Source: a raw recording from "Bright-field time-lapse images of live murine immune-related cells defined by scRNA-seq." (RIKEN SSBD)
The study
The depositors filmed single live mouse cells, isolated them with an automated cell picker and assigned each cell's type by single-cell RNA sequencing. One set covers three cell lines (T cell, leukemia, hematopoietic progenitor), the other primary blood CD4+ T, CD8+ T and B cells.

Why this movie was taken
It is one of many recordings made to pair label-free images with a sequencing-defined type; it was not chosen for an event. This cell was typed as the leukemia line; the three lines were probably imaged as a mixture (inferred from the file name). Greyscale bright field, Nikon Ti2-E, 20x objective, one focal plane; brightness is optical contrast and depends on focus, not a reporter. 30 frames, 1 min apart, 0 to 29 min. The field is a 32 x 32 µm crop, enlarged 4x (0.08 µm per pixel as shown), with fixed contrast and no frame averaging. The crop appears re-centred on the cell in each frame, so travel across the dish cannot be read. No treatment, stimulus or control is recorded; medium, temperature and substrate are unknown.

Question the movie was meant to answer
What do the shape, outline and internal texture of this cell look like over 29 min, and do they change?

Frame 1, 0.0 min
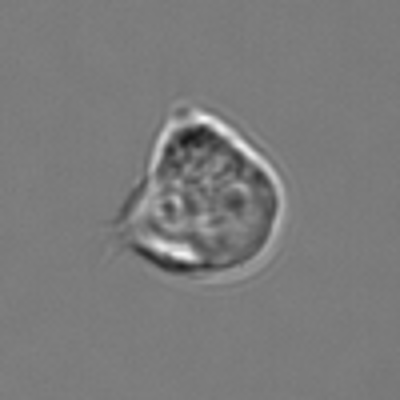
This is a single mouse leukemia cell, typed by sequencing, about 12-13 µm across. In blood-lineage cells of this kind, a contractile actin-myosin cortex under the membrane sets the outline. Left unattached and unpolarised, it pulls the cell round, while local actin growth, adhesion or cortical weakening makes protrusions, tails or blebs. Inside, a large nucleus shares the space with mitochondria, vesicles and granules, which scatter light and give the texture seen here without any label. The recording asks how stable this shape and texture are over 29 min with no recorded stimulus; it cannot show whether the cell travels.

The cell starts out polarised rather than round. One side is smoothly curved, as expected where cortical tension dominates, while the opposite side is drawn into two corners. One narrows to a blunt tip bearing a tiny knob, possibly a small bleb. The other extends a thin, low-contrast flap with fine threads, probably a lamella with filopodia or a tail with retraction fibres; one frame cannot tell which. Dense granular material packs beneath the blunt tip, and the interior is coarsely mottled. Two ringed dark spots could be nucleoli or vacuoles, since no nuclear boundary is clear. The continuous outline suggests an intact cell, with no obvious sign of division or death.

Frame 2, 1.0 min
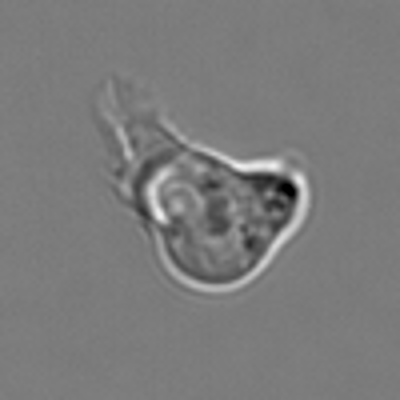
The cell has enlarged its thin protrusion and swung its whole polarity axis within a minute, so this is an actively remodelled shape. The knobbed tip, its dense granules and the flap have all turned about 70° the same way and kept their order around the cell. That fits the body pivoting better than one pole dissolving and another forming, though a single one-minute step hides the path.

The flap now reaches several micrometres beyond the thick body as a pale, folded sheet with ridged edges. Probably actin polymerisation spread it as a ruffling lamella, at a speed other leukocytes can reach; turning or unfolding into focus may add to the apparent growth. This favours a lamella over a retracting tail.

The opposite tip is now more sharply set off by a concave flank, and its granules are more tightly packed. It could be a uropod, the contractile rear where leukocytes gather organelles, but without travel data, front and rear remain a guess.

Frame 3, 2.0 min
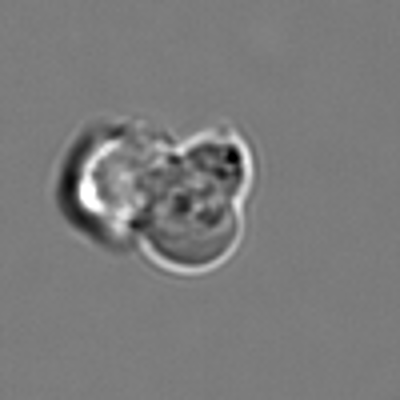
The cell has replaced its thin flap with a thick, rounded lobe and now has three lobes, so that protrusion was short-lived. The threads and ridges of the sheet are gone. The lobe in their place has a broad dark rim around a bright arc, the reverse of the sharp outline elsewhere, so it probably lies at a different height. An arc like this already edged the thick body at the flap's base, so cytoplasm may have pushed outward while the sheet folded up or retracted. Blebbing driven by cortical pressure is also possible.

The granule-rich pole and its small knob still lie roughly opposite, so the polarity axis persists, but it has turned back by about 30-40°, against the first minute's swing. The cell is rocking rather than spinning one way. New indentations set this pole off from a smooth lobe about 8 µm wide, which seems large for a bleb and may hold the nucleus. Uneven actin-myosin tension probably makes these constrictions. Three unequal lobes do not look like cytokinesis.

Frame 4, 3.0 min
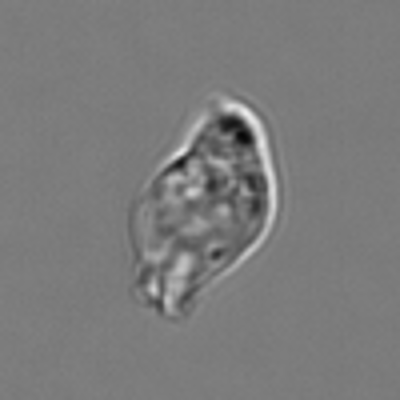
The cell has pulled its three lobes into one elongated, teardrop-shaped body, so the constrictions were brief and were not a division furrow. The deep notch beside the smooth lobe has gone and that lobe is now a gentle flank, which suggests local cortical tension relaxed or the body was stretched along its long axis, now roughly 18 µm.

The thick lobe with the dark rim is also gone. A narrow end bearing pleats and short tips stands in its place, with a thin, faint margin along one side. The lobe probably emptied back into the body and left folded membrane or ruffles, though settling flatter into focus could also explain its loss.

The granule pole, its knob, the remaining notch with a dark patch beneath it, and the smooth flank keep their order and have all turned the same way, the granule pole by about 45° and the narrow end by about 65°. The shared turn favours the body pivoting over a new axis forming, and the difference means the cell also straightened. The granules stay packed at their pole, so internal polarity outlasts the changing outline.

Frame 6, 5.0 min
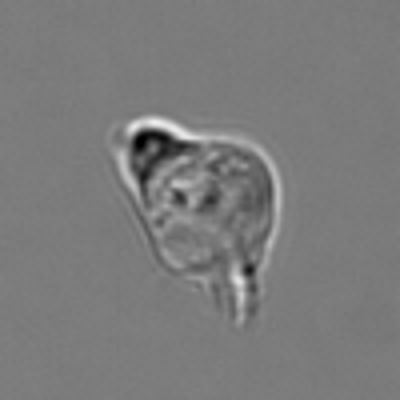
The cell has shortened from a teardrop into a compact body about 11 µm wide while keeping its two opposite poles, so cortical tension is probably rounding the middle. At 4 min a broad shoulder stood out on one flank and a smaller bulge on the other, beside the pleated end; both are now largely absorbed into the body.

The granule pole swung about 35° in the first minute and 20-25° in the second, with its knob always in place, which supports pivoting. The pleated end turned less, about 20° a minute, so the body also bends. The folds there spread into a low fringe before drawing out into narrow, ridged processes about 5 µm long, as expected of a ruffling sheet that keeps reorganising, though retraction fibres remain possible.

The organelles at the granule pole now form a dense cap with a smooth, concave inner edge. Curved lines beneath it bend around two dark spots, suggesting a nucleus with nucleoli that confines the cap. A change in height within the focal plane could also darken the cap and reveal this boundary.

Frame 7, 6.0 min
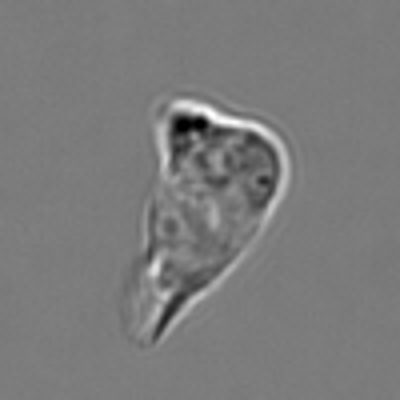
The cell has stretched again, from a compact body into a wedge nearly 20 µm long including its thin end, so the rounding at 5 min was a passing state. The shoulder beside the pleated end is gone and the body now tapers smoothly into it. Cytoplasm was probably drawn or squeezed into that end by uneven cortical tension.

The narrow ridged processes have been replaced by a continuous folded sheet with a faint rounded margin. This favours a reorganising lamella over retraction fibres. Both poles have reversed the direction of the previous minutes, the granule pole by 25-30° and the sheet by about 40°, so the cell rocks to and fro and bends rather than rotating steadily.

The concave granule cap has broken up: two very dark bodies remain in the corner, while mottled cytoplasm fills the broad end. The curved line beneath is no longer traceable, weakening the nuclear reading. A smoother region with one ringed spot now occupies the tapering half. The nucleus may have shifted there, but a changed height in focus could also rearrange this texture.

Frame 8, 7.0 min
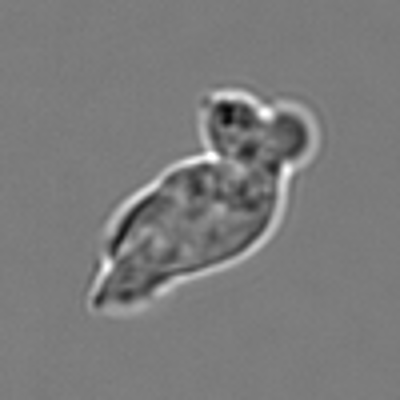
The cell has squeezed its broad, granule-rich end into a head set off by a neck about 6 µm wide, and a new rounded protrusion about 4 µm across has bulged out beside it. That protrusion is smooth, nearly free of granules and pinched at its base, the best candidate so far for a bleb. Probably actin-myosin contraction raised internal pressure and pushed fluid cytoplasm out where the membrane had come loose from the cortex or the cortex was weak; the bleb formed between frames, so its onset is unseen.

The neighbouring lobe keeps the small knob and very dark bodies, so the granule pole persists. Both poles turned about 20-25° the same way, as in pivoting. At the opposite end, the folded sheet has mostly given way to a thicker, granular tip with a faint margin, perhaps by retracting or filling with cytoplasm.

The neck resembles the brief constrictions at 2 min, and the unequal lobes do not suggest cytokinesis. The ringed spot is no longer recognisable, so the nucleus remains unplaced.

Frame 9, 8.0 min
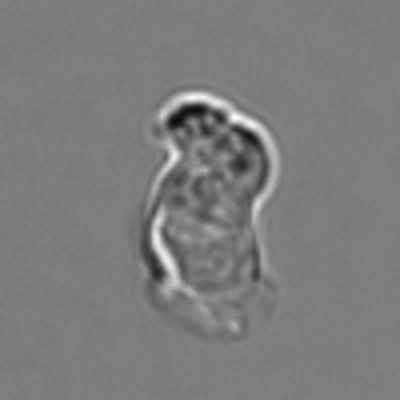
The cell has taken its bleb back into a broader shoulder and spread a thin sheet again at the opposite end. The pinched base is gone and the shoulder, about 7 µm long, now holds granules and a dark body. This fits known bleb behaviour, in which an actin-myosin cortex reforms under the membrane and pulls it in over 1-2 min (PMC4632591), although cytoplasm flowing into the bleb could also have merged it with the body. The neck has opened, leaving one notch beside the knob, so that constriction was brief too.

The pale, ridged sheet is about 10 µm wide and reaches about 4 µm beyond the thick body. Its return at the same pole suggests repeated lamellar spreading, probably by actin growth, though unfolding may contribute.

Granules and ringed, vesicle-like bodies crowd the knobbed half, while the half nearer the sheet is smoother. This strengthens the uropod-lamella reading without proving direction. Both poles turned the same way, now against the turn of the previous two minutes, the knobbed one by 30-35° and the sheet by about 50°, straightening the cell.

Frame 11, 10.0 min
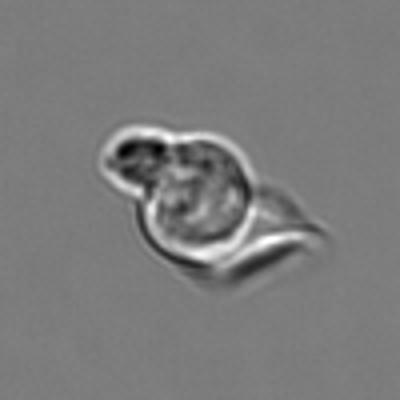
The cell has gathered most of its body into a near-sphere about 9 µm across, leaving a granule-packed head and a thin folded fin projecting from it. It first stayed elongated, absorbing the shoulder left by the former bleb as the pale sheet reached a little farther. The rounding came in the second minute, together with a very uneven turn: the head moved about 20-25°, but the protrusive end shifted by about 85° the same way. The body pivoting cannot account for that, so the cell bent sharply or the fin arose partly at a new site; a faint margin already ran up that flank at 9 min.

Stronger actin-myosin tension probably rounded the body and formed the neck, about 5 µm wide, a constriction that keeps recurring. The head retains its knob and darkest granules, fitting a uropod-like pole but not proving one.

The fin is a thick ridge that runs along the sphere's flank and extends about 6 µm beyond it, with a faint web beside it. The sheet probably folded or lifted as the body contracted, though height in focus also affects its strong contrast. The sphere may hold the nucleus; its mottled spots and curved lines show no clear nuclear boundary.

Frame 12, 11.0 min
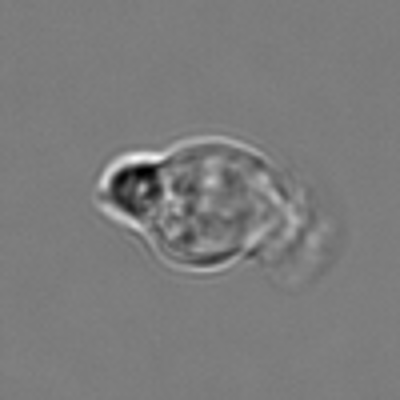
The cell has relaxed from its rounded state, and a thin sheet stands where the folded fin was, so the 10 min sphere was another passing contraction. The body is no longer round: it stays about 9-10 µm across but is drawn out and tapers into the sheet. Its thick double rim has become a fine, even outline, so it probably flattened or sank closer to the focal plane; the one-minute step cannot separate the two.

In place of the stiff-looking ridge is a faint, wrinkled fan about 8 µm wide, with a rounded margin 4-5 µm beyond the body. This fits a folded or lifted lamella opening out again. A fresh sheet is equally possible, since actin-filled sheets of migrating neutrophil-like cells last only about a minute (PMC5614560).

The neck has widened slightly, leaving one sharp notch and one gentle flank, as if cortical tension there eased. The knobbed head still holds the darkest organelles, while finer granules fill the adjoining body and the half nearer the sheet stays smoother. The head turned about 20° while the protrusive end stayed or moved slightly the other way, so the cell straightened rather than pivoted.

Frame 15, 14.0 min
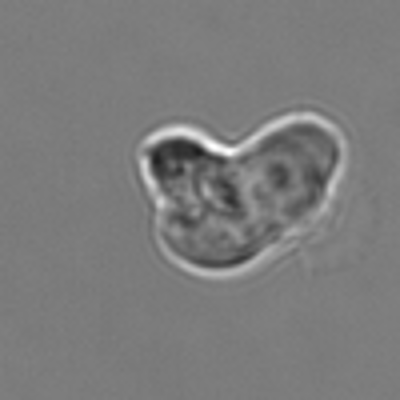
The cell has moved through compact and stretched shapes and ends in three thick lobes much like those at 2 min. Within a minute it lost its neck and most of its fan, becoming a compact body about 15 µm long with a thread of about 5 µm at one corner, either a retraction fibre or a fold seen edge-on. It then stretched to about 21 µm, tapering into a pleated point, and in the last minute replaced the point with a smooth lobe about 7 µm wide.

The lobe contains a ringed dark spot and mottled material, so it is more than a clear bleb; cytoplasm probably flowed in as cortical tension deepened the notch beside the granule pole. The nucleus may extend there, but no boundary is clear. A very faint sheet still lies along the adjoining flank, so the protrusive side has split between lobe and lamella.

The granule pole turned only about 10° or less a minute, while the opposite end moved about 30° the other way as the lobe formed, so the cell bent rather than pivoted. The knob is now only a corner. The dark cap persists, so internal polarity again outlasts the outline.

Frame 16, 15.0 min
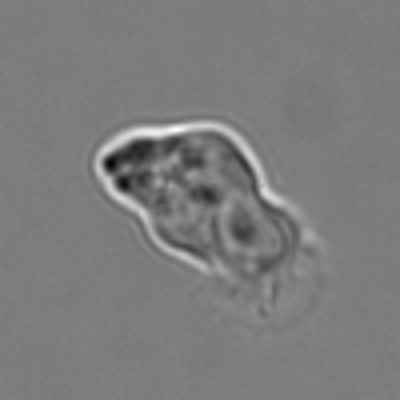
The cell has drawn its three lobes back into one elongated body, about 18 µm long, with a thin sheet at the end opposite the granules. The deep notch beside the granule pole is now only a shallow dip, so the three-lobed state was again brief, probably as cortical tension eased there. The sheet, barely visible last minute, is now a ridged fan about 10 µm wide with a rounded margin 4-5 µm beyond the body. It may be the same lamella respread by unfolding or a fresh one built by actin, since comparable sheets of neutrophil-like cells last only about a minute (PMC5614560).

The smooth lobe has probably swung toward the fan: a rounded bulge at the fan's base again holds one ringed dark spot, much like the lobe's. The granule pole barely turned, so this is mainly bending and reshaping rather than pivoting.

The granule pole has narrowed, with two very dark bodies at its tip. The recurring spot near the fan looks like a real body rather than a chance fold. Curved lines enclose it, so it could be a nucleolus in a nuclear lobe, though a vacuole remains possible.

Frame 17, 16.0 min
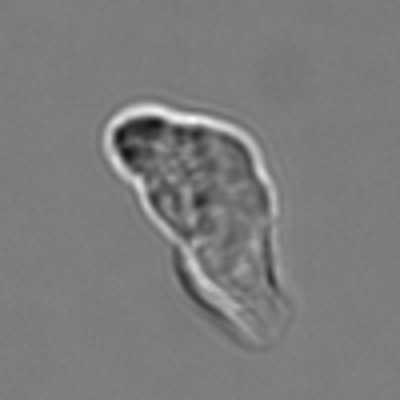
The cell has stretched into a tapering body about 23 µm long including its thin end, and has gathered its fan into a narrower, folded sheet. The 10 µm fan is now a ridged tip about 4-5 µm wide, while a thick, dark-rimmed fold about 10 µm long runs up the adjoining flank. Probably part of the lamella curled up against that side as cytoplasm filled its base. The fold's reversed contrast, like that of the lobe at 2 min, suggests a different height, though local retraction is also possible.

The granule pole has rounded from a pointed tip into a head about 5 µm wide, set off by shallow dips. Its darkest material now lines the membrane as a cap, so the organelles stay polarised. This pole and the sheet both turned about 15-20° the same way, as in pivoting.

The curved lines around the dark spot near the fan are gone and the spot can no longer be singled out from the mottling. Either it moved with the cytoplasm or it lies at another height, so the nuclear reading gains no support here.

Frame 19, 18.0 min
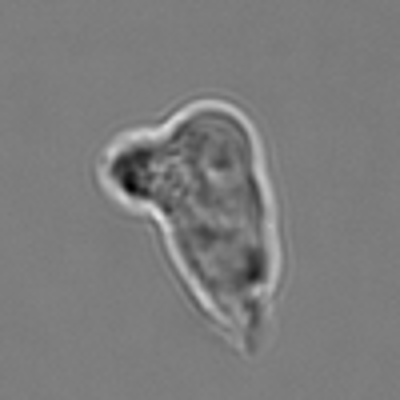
The cell has bent into a boot-like shape by pushing a smooth lobe about 7 µm wide out beside its granule pole. It formed in the second minute as the shoulder rounded up and notches deepened on both sides of the granule-packed head. Cortical tension probably tightened there and squeezed cytoplasm or the nucleus into the shoulder. The head turned about 10° each minute; the thin end first followed it by about as much, then turned 15-20° the opposite way, so brief pivoting gave way to bending.

The sheet and flank fold collapsed within the first minute into a short, high-contrast spike, and a pale, ridged tip stood there a minute later. This fits a lamella folding and unfolding, or one collapsing and another forming, though focus exaggerates the contrast.

At 17 min two rounded bodies, one ringed, lay in a smoother region bordering the granules. This revives the nucleus-with-nucleoli reading. Vacuoles remain possible: the spots are less distinct now, and no complete boundary is visible. The dark cap still marks the same pole.

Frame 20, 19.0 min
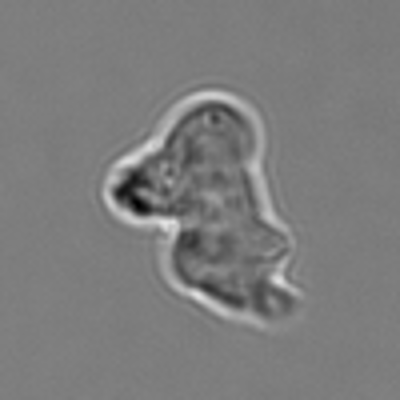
The cell has returned to a three-lobed state like those at 2 and 14 min, this time by filling out the half nearest the sheet. That half widened from a taper to a lobe about 10 µm across, and the shallow flank dip beside the granule-packed head became a sharp notch. The cortex probably tightened there while cytoplasm was pushed toward the sheet end, though local bending could also deepen the notch.

The pale, ridged tip has been replaced by an angular, creased corner and a short, dark-rimmed stub. The lamella probably folded back and split into two areas as its base filled. Its end swung about 25° and the head about 10° the same way, so pivoting and bending combine again.

The granule cap is now a forked pair of very dark bodies, still at the same pole. The opposite smooth lobe persists, with one small ringed body at its tip, probably a vesicle. The two possible nucleoli seen at 17 min cannot be followed, so the nucleus remains unplaced.

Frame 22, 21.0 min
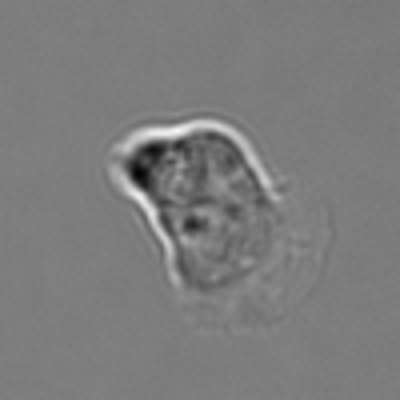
The cell has pulled its three lobes into one compact body, about 13 by 9 µm, and spread its broadest lamella yet opposite the granules. In the first minute the smooth lobe sank back and the creased corner and stub gave way to a crinkled edge, with a dark-rimmed fold up the flank. In the second minute the notch opened and the fold vanished as a faint, finely ridged sheet appeared, spanning roughly 15 µm and reaching 4-5 µm beyond the body. Either folded membrane opened out or actin built a new sheet, and the speed does not choose between them: neutrophils unwrinkle surface membrane while spreading in under 100 s (PMC5575107), and neutrophil-like cells form and lose actin-filled sheets within about a minute (PMC5614560). Both probably contribute.

The granule pole has turned about 20° while the sheet end moved less and partly the other way, so this is reshaping and bending more than pivoting. The dark cap persists.

A curved line now separates the granules from a smoother region holding a strong dark spot and a fainter one. Similar paired spots lay in that half in the last two minutes, reviving the nucleus-with-nucleoli reading there, though vacuoles remain possible.

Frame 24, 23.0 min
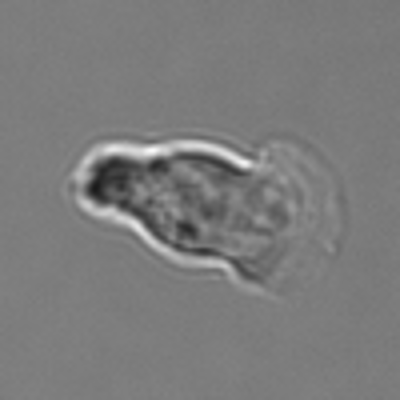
The cell has stretched from its compact shape into a straighter body about 22 µm long including its lamella, which stayed open while the body changed. In the first minute the body rounded into a dome and its smooth flank bulged over part of the sheet. It then lengthened, and shallow dips set off a granule-packed head about 5 µm wide, probably as cortical tension squeezed cytoplasm toward the sheet.

The sheet, now about 13 µm wide, has swung roughly 40°, the granule pole about half as far the same way, so pivoting and straightening combine. Ridges now run parallel to its rounded margin, as expected of ruffles in an actin-driven lamella, though focus fringes could add to them. A short thread at its corner is probably a fold or retraction fibre.

The strong dark spot persists in both new frames, so it is a real body, but the curved line beside it is lost and granules now reach it. That weakens the nuclear boundary reading; a nucleolus, vacuole or large granule all remain possible.

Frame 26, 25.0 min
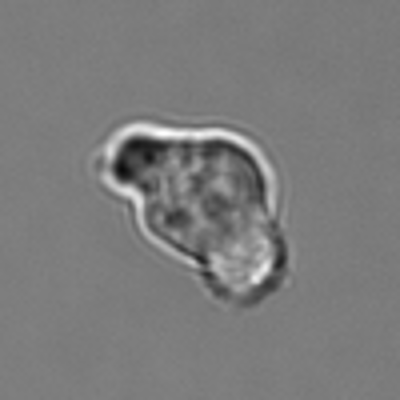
The cell has collapsed its wide lamella into a thick, rounded lobe and shortened from about 22 to 17 µm. In the first minute the sheet crumpled into a dark crease and a spike about 4 µm long at one corner, leaving only a faint margin along the adjoining flank. By the next minute these had given way to a lobe about 7 µm wide, with a dark rim around a bright arc, like the one at 2 min. The crumpling seen here supports the idea that such lobes form as the sheet folds up; the membrane probably lifted or curled, and cytoplasm may have entered it. Neutrophil-like cells likewise lose most of their sheets by collapse into a tangle of thin processes (PMC5614560). A blunt bleb is less likely, given the creases, but the step itself is unseen.

A notch sharpened beside the head in the second minute as the body widened, probably through local cortical contraction. The protrusive end swung about 50°, nearly all in the first minute, and the head only about 20° the same way, so the cell bent more than it pivoted.

The dark cap and knob persist. The strong dark spot stays near the same flank, now with a fainter partner, but no boundary encloses them.

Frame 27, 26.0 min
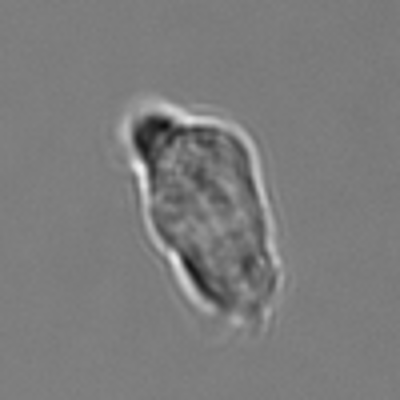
The cell has straightened into a nearly parallel-sided body about 18 µm long and 9 µm wide, and has merged its thick lobe into it. The lobe's dark rim and bright arc have given way to a granular, tapering end with the same outline as the rest of the body, plus a short fringe of pleats and threads. This repeats the step from 2 to 3 min. Cytoplasm probably filled the folded lamella, leaving leftover membrane at the tip, though settling into focus could also change its contrast.

The deep notch beside the head is now a shallow dip, as if cortical tension there eased. The head turned about 20-25° and the opposite end about 10° the same way, again combining pivoting with straightening.

The granule cap persists in a smaller head about 4 µm wide. Its blurred outline suggests that it lifted while the finely outlined body flattened or settled; the knob is not distinguishable. The strong dark spot has faded into even mottling, so it offers no firm nuclear landmark.

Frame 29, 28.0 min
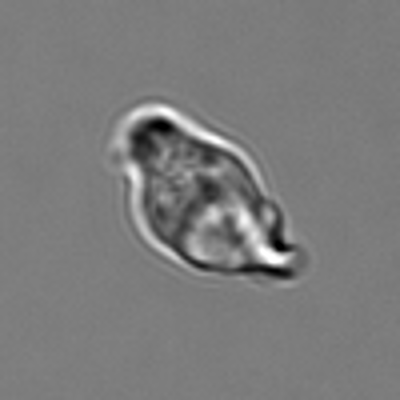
The cell has thrown out its longest lamella yet and lost it again, all in two minutes. In the first minute the tapering, granular end became a pale sheet about 11 µm wide reaching roughly 8 µm beyond a body shortened to about 12 µm. Probably that end flattened as folded membrane opened and actin pushed the margin out; the ridge parallel to the margin fits a ruffle. By 28 min a dark-edged spike about 4 µm long with a small loop beside it stood in the sheet's place, probably crumpled or curled-up membrane, as at 17 min.

The sheet end swung about 30° one way, then nearly 70° back past its starting direction, while the granule pole ended about where it began, so this is bending rather than pivoting. The dark cap persists and its knob is faintly visible again, so it was not lost at 26 min.

A curved line now bounds a bright area with a dark centre near the spike. It could be the nucleus, but its brightness runs into the spike, favouring a fold or raised surface.

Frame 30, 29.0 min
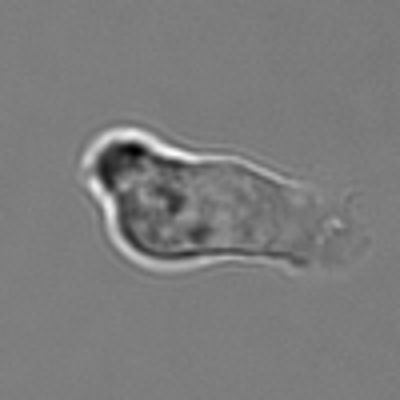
The cell has ended the recording stretched out, with a thin lamella where the crumpled spike had been, so the collapse at 28 min was one more passing phase. The body has lengthened from about 14 to 18 µm and now runs smoothly into a faint sheet, about 7 µm wide and 4-5 µm long, with small creases near its margin. Folded membrane may have opened as cytoplasm spread into that end, or actin may have built a new sheet. The bright, curved-edged area at the spike's base vanished with it, which supports a fold or raised surface over a nucleus. Two dark bodies remain mid-cell without an enclosing boundary, so the nucleus stays unplaced.

Both poles turned about 20-25° the same way, so whole-cell pivoting has resumed after the bending. The dark granule cap persists, though the knob is no longer clear. Over 29 min, the outline changed almost every minute while the granule pole endured, with lamellae recurring opposite it; whether that axis drives migration remains unknown.

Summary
This single leukemia cell continually remodels its surface around a lasting internal polarity. A contractile actin-myosin cortex probably rounds, notches and squeezes the body, while actin growth and unfolding membrane probably spread a lamella opposite a granule-packed pole. The cell began compact with a small flap (0 min), which enlarged (1 min) and gave way to a thick lobe (2 min). It then shifted irregularly between stretched (3, 6, 16, 23, 29 min), compact or rounded (5, 10, 21 min) and three-lobed shapes (2, 14, 19 min), most lasting a minute or two. No regular rhythm shows, though one frame a minute would miss a fast one, such as the roughly 100 s shape oscillation of migrating T cells (PMC9090490). One bleb-like bulge appeared at 7 min and merged into a shoulder by 8 min. Lamellae repeatedly spread (8, 15, 21, 27 min) and gave way to ridges, spikes or lobes (10, 17, 24-25, 28 min). The granules stayed at one pole throughout, although their packing varied. The poles often turned together but by unequal amounts and with reversals (after 1, 5 and 7 min), so the cell rocks and bends rather than spinning. No division or death was seen.

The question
The movie answers the question partly: clearly for outline, less so for internal texture. The outline is polarised and changes almost every minute, from compact (0 min) to wedge-shaped (6 min), three-lobed (14 min), broadly fringed (21 min) and elongated (29 min). Texture has a stable and a changing part. A dark granule cap stays at one pole in all these frames, while the mottling, ringed bodies and curved lines elsewhere come and go. The single focal plane cannot separate organelle movement from height changes, so the nucleus is never firmly placed, and a raised head may add to the cap's darkness. This behaviour is not a fixed signature of the line. Of three other leukemia-line cells in the dataset, one is similarly polarised, with a dark head and recurring opposite sheets, one alternates between round and protruding, and one stays nearly round and still. One T-line and one progenitor-line cell were also rounder, but such small numbers cannot define any type.

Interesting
1. The dark granules keep their pole through every shape change (0-29 min), with lamellae recurring on the far side. This could be a uropod-lamella axis; in migrating dendritic cells, lysosomes move to the uropod and promote its contraction (PMC8184920). I am confident of the polarity, but not of direction or organelle identity. Uncropped tracking, with labels for mitochondria, lysosomes, centrosome and a uropod marker such as ezrin or CD44, would test it.

2. The lamella is lost and regained within 1-2 minutes (9-11, 16-18, 27-29 min). Either folded membrane reopens, as wrinkled membrane does in spreading neutrophils (PMC5575107), or each sheet is new: in neutrophil-like cells, actin-filled sheets last about 60 s and mostly collapse into filopodia-like tangles (PMC5614560). The changes are clear, but this movie cannot choose. Imaging every 1-2 s in three dimensions with membrane and F-actin markers, with and without Arp2/3 inhibition, would separate unfolding from growth.

3. Notches recur beside the granule pole (2, 7, 10, 14, 19, 25 min), perhaps marking a contractile ring or a nucleus squeezing through. Recurrence is fairly certain; the cause is a guess. Myosin II and DNA labels, plus myosin or ROCK inhibition, would test both ideas.

